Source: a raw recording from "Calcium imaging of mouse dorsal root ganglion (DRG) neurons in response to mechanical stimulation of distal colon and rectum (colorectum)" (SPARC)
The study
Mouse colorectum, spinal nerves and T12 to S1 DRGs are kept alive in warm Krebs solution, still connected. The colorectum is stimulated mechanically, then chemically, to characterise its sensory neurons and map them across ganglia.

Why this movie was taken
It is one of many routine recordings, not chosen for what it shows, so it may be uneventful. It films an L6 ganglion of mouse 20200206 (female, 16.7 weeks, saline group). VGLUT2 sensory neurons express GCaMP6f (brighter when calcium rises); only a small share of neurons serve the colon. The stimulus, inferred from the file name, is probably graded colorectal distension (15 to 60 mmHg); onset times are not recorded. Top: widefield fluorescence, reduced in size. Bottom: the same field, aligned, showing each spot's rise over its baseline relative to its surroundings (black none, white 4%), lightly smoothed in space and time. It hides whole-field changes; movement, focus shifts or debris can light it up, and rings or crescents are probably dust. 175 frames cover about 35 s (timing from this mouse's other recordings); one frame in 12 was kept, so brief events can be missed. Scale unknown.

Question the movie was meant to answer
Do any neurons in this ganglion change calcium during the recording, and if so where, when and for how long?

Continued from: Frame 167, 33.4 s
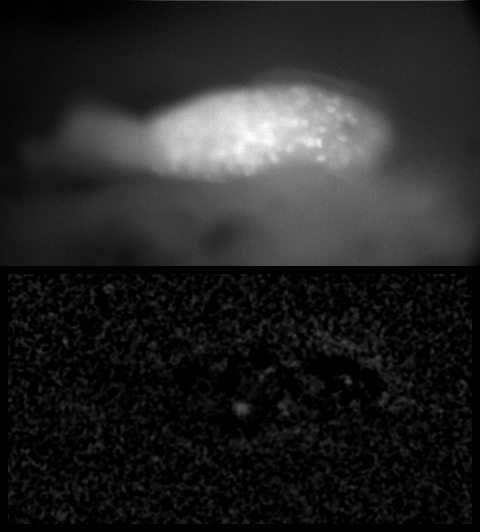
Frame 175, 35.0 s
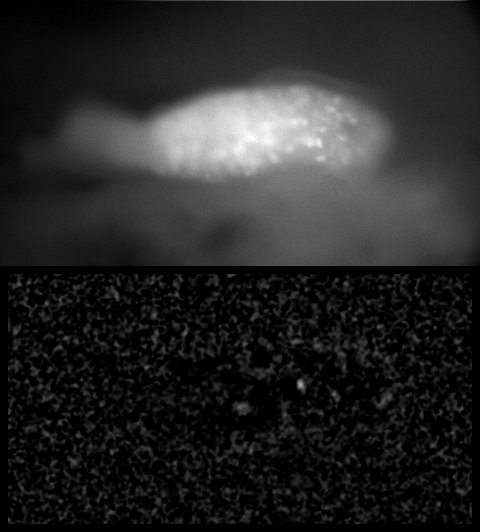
One compact cell between mid-ganglion and the far-end cluster gains calcium just as the recording ends, with no step under way. It condenses from a faint patch at 34.0 to 34.2 s, is distinct by 34.4 s and bright from 34.8 to 35.0 s, when its fluorescence is about 2% above its earlier level. The tissue is nearly steady and the stretch-driven pair stays absent, so spontaneous or delayed firing is plausible. Its decay is not recorded, and the spot is slightly elongated and lies beside a dimming soma, so a small shift cannot be excluded.

The soft neuron nearer the lower margin dims and blurs by 34.0 s, then partly recovers by 35.0 s, changes close to the noise.

Overall, a group of far-end neurons brightened in four epochs of about 5 s, most of them from the first, and dimmed after each release. One lower-margin neuron fired only at the later three onsets, and another fired once, within the second epoch. The epochs fit four distension steps, so most of these cells are probably stretch-sensitive colorectal afferents, although movement that accompanied each step colours the pattern and the pressure trace is not recorded.

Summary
The L6 ganglion holds sensory cell bodies whose axons link the periphery to the spinal cord. Spikes invading a soma open calcium channels, so GCaMP6f brightens quickly and fades as calcium is cleared. Here about ten soma-sized places, most of them at the far end, brighten by about 1 to 4% in four epochs: about 7.2 to 12.3, 13.7 to 18.7, 20.2 to 25.2 and 26.7 to 31.8 s. Each lasts about 5 s and the gaps are about 1.5 s.

At each epoch's start and end the tissue around the ganglion changes brightness and shifts. The drop at onset grows from about 0.6 to 1.2, 2.2 and 3%. Four 5 s steps of 15, 30, 45 and 60 mmHg are the distension protocol in this kind of preparation (PMC6513768), so these epochs are very probably the four steps. Two other distension recordings of this ganglion show similar epochs; a recording during fluid flow does not.

Each step also shifts the ganglion, by no more than about a tenth of a small soma's width, and arcs, streaks and dark areas between cells come partly from that.

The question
Yes, probably. A far-end group, including a bright pair and the round soma on the nerve side of the cluster, gains calcium in all four epochs. Three things favour firing over movement. The rises remain as whole somata when the best-fitting shift, tilt and focus change are allowed for. After the second and third releases the tissue snaps back within a few tenths of a second, while the cells decay over the following second, with a time constant near 0.4 s. And cells differ: the pair grows stronger with each step (about 2.8, 3.7, 3.8 and 4.3%), while the round soma adapts within steps. Two lower-margin neurons are also convincing. One near the nerve fires for under a second at the last three onsets (13.9, 20.3 and 27.0 s); the other fires once, from 15.1 to 18.9 s. Weaker candidates are an upper mid-ganglion spot (19.5 to 23.1 s), a soft mid-ganglion neuron that rises slowly, and a compact cell at 34 to 35 s. The pressures and their true onset times are inferred, and single spikes could be missed.

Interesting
1. Most far-end cells already respond in the first epoch. If that was 15 mmHg they are low-threshold afferents, while the phasic lower-margin neuron, seen only from the second, would have a higher threshold. I am fairly confident of the pattern, less of the pressures. The pressure log, or repeating the steps in random order, would settle it.

2. The round soma's position also brightens in three other recordings of this ganglion, one of them during fluid flow, and the phasic neuron's position brightens during flow too. Both may be afferents sensitive to stretch and mucosal shear. Movement accompanied every stimulus, so a calcium-insensitive label, or blocking spikes in the nerve, is the test.

3. The cell brightest at rest at the far end dims slowly through the recording while its neighbours respond. It may have been firing at rest and fallen silent, or it may be bleaching or shifting in focus. A longer baseline and ratiometric imaging would tell.

